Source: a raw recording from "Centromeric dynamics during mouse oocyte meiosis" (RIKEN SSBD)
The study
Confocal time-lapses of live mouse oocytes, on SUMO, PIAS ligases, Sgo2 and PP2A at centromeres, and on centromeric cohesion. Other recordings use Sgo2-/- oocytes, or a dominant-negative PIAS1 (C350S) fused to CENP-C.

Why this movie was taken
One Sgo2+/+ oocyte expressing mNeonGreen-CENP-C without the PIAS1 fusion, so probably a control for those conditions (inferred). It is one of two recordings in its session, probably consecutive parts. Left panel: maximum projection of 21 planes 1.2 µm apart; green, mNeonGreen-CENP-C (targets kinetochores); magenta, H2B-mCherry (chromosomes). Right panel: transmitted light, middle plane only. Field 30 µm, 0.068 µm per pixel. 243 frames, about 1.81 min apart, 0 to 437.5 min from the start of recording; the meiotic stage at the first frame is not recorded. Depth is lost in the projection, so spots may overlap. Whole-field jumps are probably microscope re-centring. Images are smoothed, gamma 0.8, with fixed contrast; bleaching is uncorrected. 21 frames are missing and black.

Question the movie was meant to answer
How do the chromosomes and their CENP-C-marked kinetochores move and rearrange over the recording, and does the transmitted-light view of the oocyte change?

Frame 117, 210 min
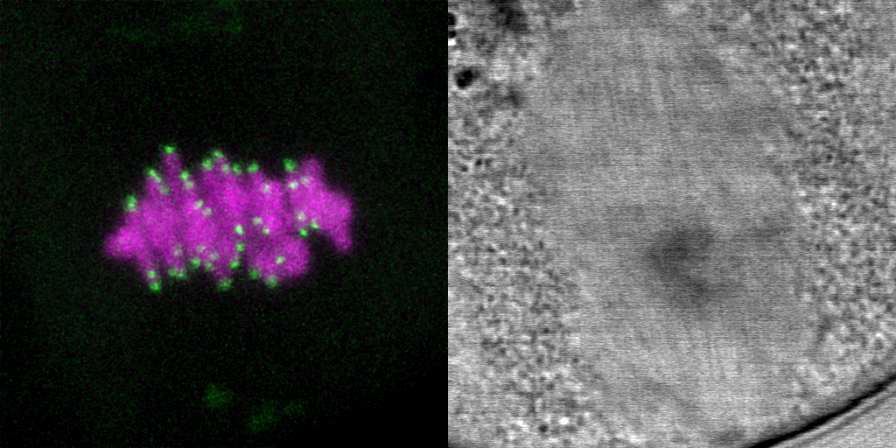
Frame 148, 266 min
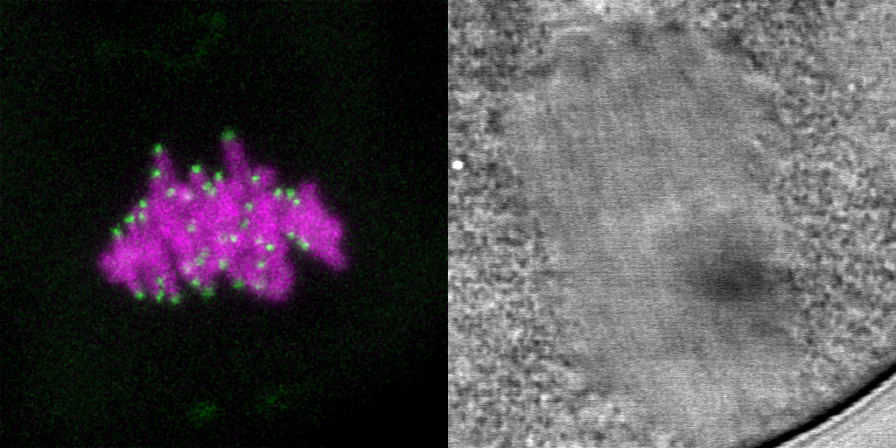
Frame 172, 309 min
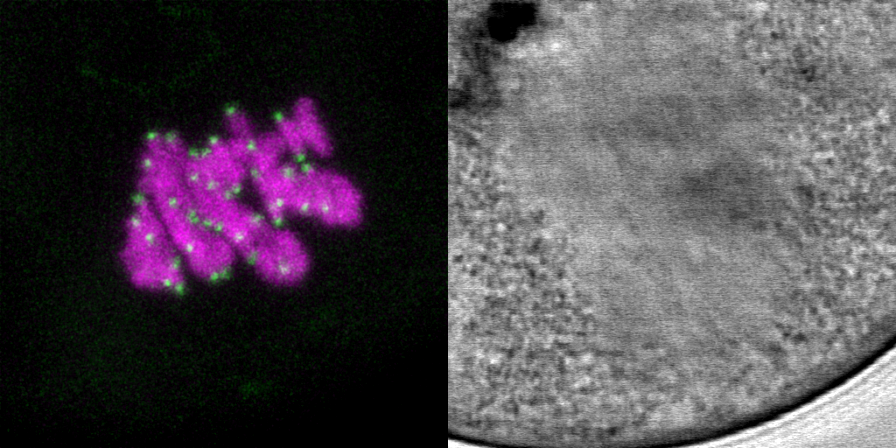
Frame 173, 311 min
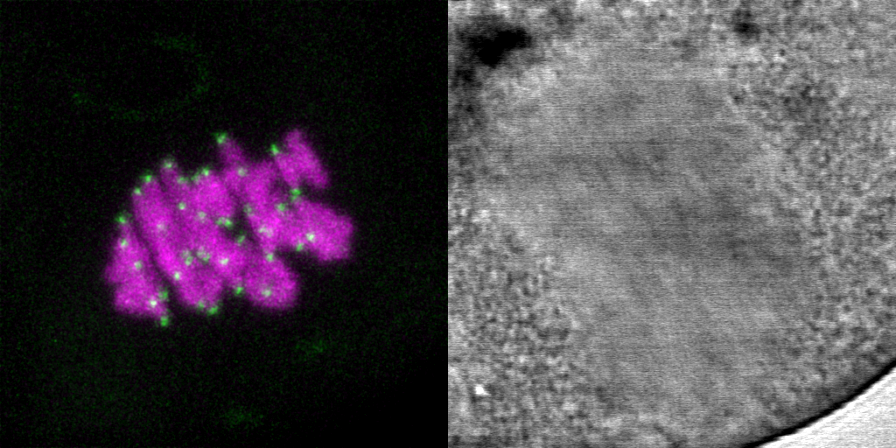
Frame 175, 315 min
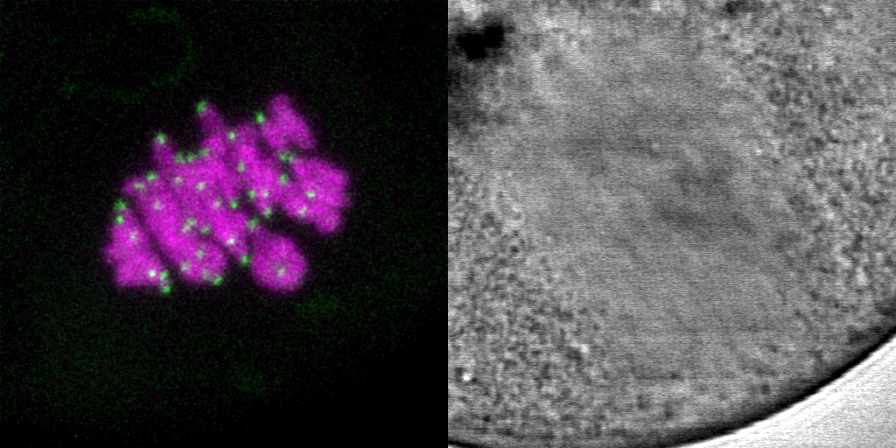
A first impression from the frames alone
One rounded bivalent may stay misoriented for about three hours. The notes treat the exits at 259-262 and 324-333 min as brief excursions. A rounded lobe occupies the same site at 186, 199, 210, 237-249, 275, 309-336, 362 and 374 min, while its neighbours are long and parallel to the spindle axis. It usually shows one CENP-C site over the chromatin. At 309-336 min another site lies at the neck joining it to the plate, about 2.7 µm away, and this could be its partner, which would set the pair across the plate and not along the spindle. A single bivalent that never orients fully could be what delays anaphase. Continuity across frames is assumed. A normally oriented bivalent seen end-on is the main alternative, but its roundness persists through several degrees of spindle turning and tipping.

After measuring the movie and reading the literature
Round chromosome pair at edge, misorientation not shown
In one mouse egg cell a round body of paired chromosomes stays at the edge of the chromosome group for much of three hours, but flattened images cannot show which two attachment-site marks belong to it, and the evidence leans weakly toward normal alignment.

Whether this body is misoriented cannot be settled here: the test needs its two kinetochores in depth, and the movie is a maximum projection.

What is seen is one round body, 3.4-4.1 µm across, with a dark centre in several frames, in one Sgo2+/+ oocyte. It leaves the plate clearly at f142-146 and f170-190. It can be followed through f100-119 and f129-208, but it merges with neighbours at f121-128, and about four foci overlie it in f121-139. A single identity for three hours is not shown. One strong focus is typical of f150-158 and f167-191 only, in 23 of 23 readable frames of the latter.

The first reader paired that focus with a lateral spot. The spot is at 2.1-2.3 µm in several frames, oblique at 46-57° and not across the spindle. It recedes behind a chromatin gap in f181, 182, 185 and 186, as a neighbour's kinetochore would, although one is near again at f187-189. I find this pairing unlikely, about 12%, but not excluded.

The alternative partner lies toward the plate, 3.6-3.8 µm away and 0-9° from the spindle axis, in 23 of 23 frames of f167-191. This looked strong, so I tested it against chance. Random points moving rigidly with the body do as well along the axis in 12% of 60 draws, and in any direction in 47%. The count alone is therefore not significant. Compared with 155 observations of other outermost poleward foci, an axial partner is more frequent (0.83 against 0.57) and a perpendicular one rarer (0.26 against 0.66), but edge position could contribute. At f142-147 both kinds of candidate are present in all six frames. The evidence leans toward alignment, and no more.

Roundness is a poor sign of misorientation. Round bodies appear in 4 of 5 other movies opened. In Sgo2+/+ L8 they are seen pole-on before anaphase, though mostly with two or more foci. In side view, an edge body in one Sgo2-/- movie and a lobe in one three-frame control movie have foci along their neighbours' direction.

I favour an ordinary ring-like outer bivalent, about 60%. A pair superimposed in depth is about 15%. Cause, attachment and any link to delayed anaphase are untested.

The source paper was not found. The nearest opened paper, PMC12457643, reports outer pairs failing to stretch under Kif11 shortage and all pairs stretching in controls. What remains new is a single example.

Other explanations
(1) Misoriented with the lateral spot as partner (the reader's): about 12%. For: it is near, 2.1-2.3 µm, in several frames and returns at f187-189, with line-minimum chromatin 0.44-0.61, comparable to the axial line (0.45-0.89). Against: it recedes behind a gap (0.14-0.32) in f181, 182, 185, 186, and is oblique, not across. (2) Pair superimposed along z, misoriented if the spindle lies in plane: about 15%. For: one strong focus inside the disc in 23/23 frames. Against: separated candidates in f143-146; L8 round bodies mostly show two or more foci. Undecidable without z. (3) Different or overlapping bivalents in turn: about 13% as the main account; the chance of some identity change over the full interval is higher, about 35%, since f121-139 has about four foci and f121-128 is unresolved. (4) Under-stretched or merotelic outer bivalent, oriented along the axis: a sub-case of the best explanation, untested without attachment markers. (5) Projection: the max projection can itself make roundness, overlapping foci and false partners, so it limits every claim here. Duplicated frames were not found; no averaging was used for the partner angles beyond smoothing and a local median of the axis.

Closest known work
Nearest opened: PMC12457643 (passages). Same: mouse oocyte meiosis I and outer-equator bivalents; these fail to stretch under Kif11 haploinsufficiency, while in controls all pairs stretch by metaphase without spatial bias and merotelic attachment favours the outer region. Differs: no single round bivalent followed in the passages read. It cites Takenouchi 2024 for inner chromosomes stretching earlier; a check did not find that paper. PMC3816256 (opened): Sgol2 loss delays biorientation. PMC3220673 (opened): a single bivalent keeps the checkpoint active in half-oocytes. PMC3898714 (opened): states that meiosis I is unaffected by rare misaligned bivalents. The last two pull in opposite directions on whether one bivalent delays anaphase. Left as new: only one followed example; no new mechanism.

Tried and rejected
Low-threshold map of foci around the body: too noisy to choose a partner. Persistence at a higher threshold looked decisive, but the displaced-point null showed it is not. The spindle axis comes from two estimates whose window medians differ by 8-14° over f100-208; both were tried separately in a check. Plate thickness rises from 8.5 µm (f121-139) to 11.2 µm (f167-191), which tipping or loosening could cause. Anaphase delay: untestable, since starting stage is unknown and L8, dividing by f130, is not stage-matched. PIAS1(dn) and the other unopened movies were not checked.

